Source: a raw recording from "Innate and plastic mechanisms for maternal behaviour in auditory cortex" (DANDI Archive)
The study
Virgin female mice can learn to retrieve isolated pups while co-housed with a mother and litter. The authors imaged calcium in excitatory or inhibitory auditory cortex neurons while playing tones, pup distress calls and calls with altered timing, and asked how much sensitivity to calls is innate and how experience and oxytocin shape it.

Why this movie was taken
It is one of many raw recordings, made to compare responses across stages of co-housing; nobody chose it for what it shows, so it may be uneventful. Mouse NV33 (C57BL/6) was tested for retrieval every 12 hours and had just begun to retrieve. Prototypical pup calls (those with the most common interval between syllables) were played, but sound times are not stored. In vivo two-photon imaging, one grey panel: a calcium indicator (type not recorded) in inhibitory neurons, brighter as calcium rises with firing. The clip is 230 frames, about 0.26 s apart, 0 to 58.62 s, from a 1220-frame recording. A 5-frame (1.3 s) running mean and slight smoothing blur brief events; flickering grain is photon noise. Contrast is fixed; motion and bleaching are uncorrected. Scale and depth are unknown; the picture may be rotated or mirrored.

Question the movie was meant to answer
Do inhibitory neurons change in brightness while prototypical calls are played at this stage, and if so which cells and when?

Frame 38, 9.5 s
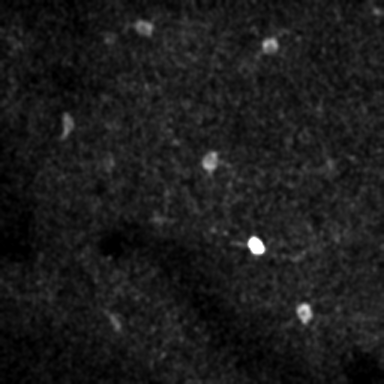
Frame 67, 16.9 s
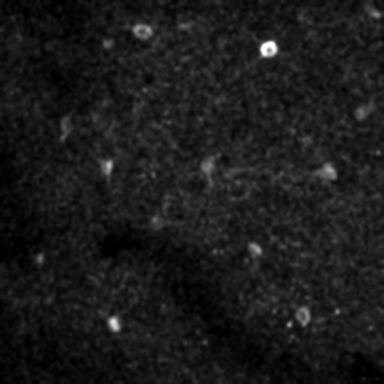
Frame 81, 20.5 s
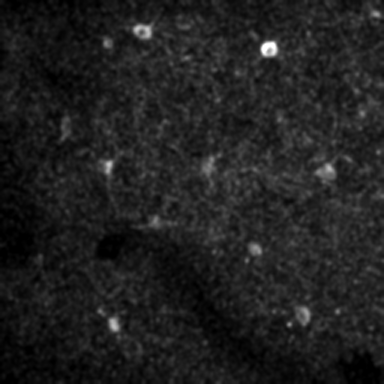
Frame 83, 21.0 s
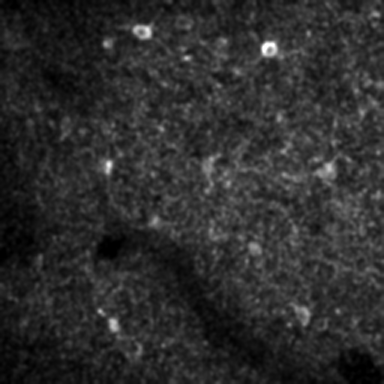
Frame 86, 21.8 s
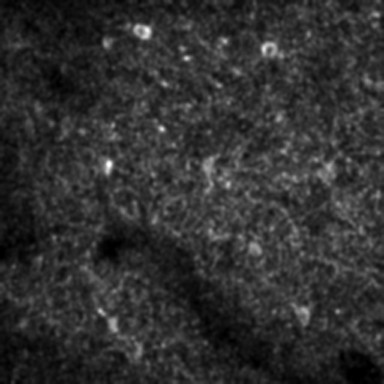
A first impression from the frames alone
The two weak flares fall in the cycles with sideways slides and long firing of the oval cell. Seen: the six scheduled slots run strong, weak, strong, strong, weak, strong. Both weak slots (near 11.3 and 42.2 s) coincide with a sideways slide and a several-second surge of the oval interneuron; no strong slot does. The first surge and slide begin about 3 s before the weak flare; the second begins around its block start. Established elsewhere: locomotion and arousal can suppress auditory cortical responses and change firing differently among interneuron classes. Inference: a moving or aroused state may gate the shared response down while one interneuron fires. Alternatives are that the slide moves the plane into sparser neuropil or prevents the small depth shift that helps make a flare. Two events cannot decide.

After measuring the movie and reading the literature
Weak flares follow the three-slot cycle, not movement
Two of six calcium flashes across one field of a mouse's hearing cortex were weak, and both came when the tissue slid and one cell lit up, but the same every-third slot is weak in most of five other recordings, often with the tissue still, so the repeating order of the sounds explains it better than movement does.

In an awake mouse's auditory cortex, the fibres of inhibitory neurons brighten together on a regular schedule while calls are played. The first reader noticed that two of six flares were weak, and that both coincided with a tissue slide and seconds of firing in one oval interneuron. The suggestion was that a moving or aroused state turns the shared response down. (Wakefulness and movement are inferred; neither is recorded in the file.)

The coincidence is real: 2 of 2 weak slots, 0 of 4 strong ones. The neuropil rose 77, 10, 58, 82, 6 and 55%, with peak displacements of 3.3 and 3.9 pixels around the weak slots and at most 0.9 around the strong ones. The oval cell roughly tripled in both slides, but also surged at 26 and 55 s without one. Cells change shape and appear during slides, so depth probably changed.

What cannot be tested comes first. Sound times, running and pupil are missing, and in this movie slide and slot position are fully confounded.

But the weak slots are also every third slot. I numbered slots by raw frame, every 40 frames, in all six recordings. Third slots are lower than every measured neighbour in 10 of 12 cases, or 8 of 10 without this movie. The separation is complete in this movie and three others, and fails in 902 and 819, where responses are near noise (p = 0.05 together). With the position fixed from this movie, permutation gives p = 6e-5 for the five others and 0.0009 for the three other mice. It survives dropping any one movie and using unaligned data, and vanishes in windows 8-32 frames away from the response.

Movement does worse. Among ten third slots in other movies, seven were still, and five of these were weaker than their neighbours. Strong flares occur with displacements of 1.2-1.8 pixels, though never with 3. Displacement does not predict flare size over 28 slots (r = 0.00). The one large slide elsewhere, in 902, did fall on a weak slot, but again a third one.

The best explanation, about 80%, is a repeating three-slot sound cycle whose third member drives inhibitory neuropil least. The session name lists three calls; that they were played in that order is inference. Unexplained is why the same position is weakest in NV41, where sounds were pitch-shifted. Spatial patterns did not distinguish the sounds.

Movement is known to reduce auditory cortical responses (PMC10499203, nearest; also PMC8058405, PMC6751373), so an added contribution remains possible. The source paper could not be read. I score this low: a true coincidence that stimulus order explains better, with nothing left as new.

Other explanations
1. Moving or aroused state gates the response (the reader's reading). For: 2 of 2 weak slots overlap a slide; 902 block 23 too; movement suppression is published. Against: third slots are weak in still tissue (5 of 7 below 0.6 px); strong flares occur with displacement (912 block 22, 1.5 px, 0.58; 1013 block 6, 1.8 px, 0.14; 1064 block 9, 1.15 px, 0.24), though none of these reaches 3 px; r = 0.00 over 28 slots. Main cause about 8%. An added effect is not excluded.

2. Slide moves the plane to sparser neuropil. For: cells appear and change shape. Against: aligned neuropil during slides is 336, not below 318-330 in nearby quiet periods (294 just before the first slide); in 902, 189 in the slide vs 173. This does not exclude imaging less responsive neuropil. About 5%.

3. Flares are focus shifts that the slide prevents. Against: flares are locked to a 40-frame schedule, clearly in four movies from three mice. Weak point: small lateral shift does not exclude axial shift. About 3%.

4. The oval cell suppresses the local response. Its other two surges fall between slots, so untested. About 2%.

5. Chance order. Against: the permutation above. About 2%.

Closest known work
Nearest opened: PMC10499203 (passages). Two-photon imaging of excitatory neurons in awake mouse auditory cortex; locomotion gave a net suppression of baseline-subtracted sound responses, complex sounds included. Same: cortex, method, direction. Differs: locomotion was measured and cells were excitatory; here it was not measured, and the weak slots follow slot position. Nothing is left as new.

PMC8058405 (passages): running raised spontaneous and lowered evoked firing; not mediated by VIP cells. Differs: running measured, not this imaging.

PMC6751373 (passages): movement decreased stimulus-related spike rates. Differs likewise.

PMC7318612 (not opened; search summary): axial motion artefacts in behaving mice.

PMC8387235 (passages): co-housed virgins, auditory cortex responses to calls; does not address this.

PMC7677212: source paper, not available.

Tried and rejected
Two scripts failed and were rerun (reruns 7 and 16). Free peak-finding was replaced by fixed windows in absolute raw-frame blocks. Fine spatial patterns do not identify the sound: strong flares correlate 0.47-0.56 with each other whatever their cycle position, which gives no support to distinct sounds at slots 1 and 2; the weak pair correlates 0.29 but shares a slide. Periods 2 and 4 fit worse.

Processing: the 3-7 frame running mean (0.8-1.8 s) blurs onsets but cannot make or remove a 10 s cycle, and single fixed contrast per movie cannot change one slot relative to another except by clipping, which affects few bright pixels. The smoothing windows differ between movies, so amplitudes should not be compared between them. The excerpt holds only two third slots per movie, so it is what makes the slide coincidence look like a rule.

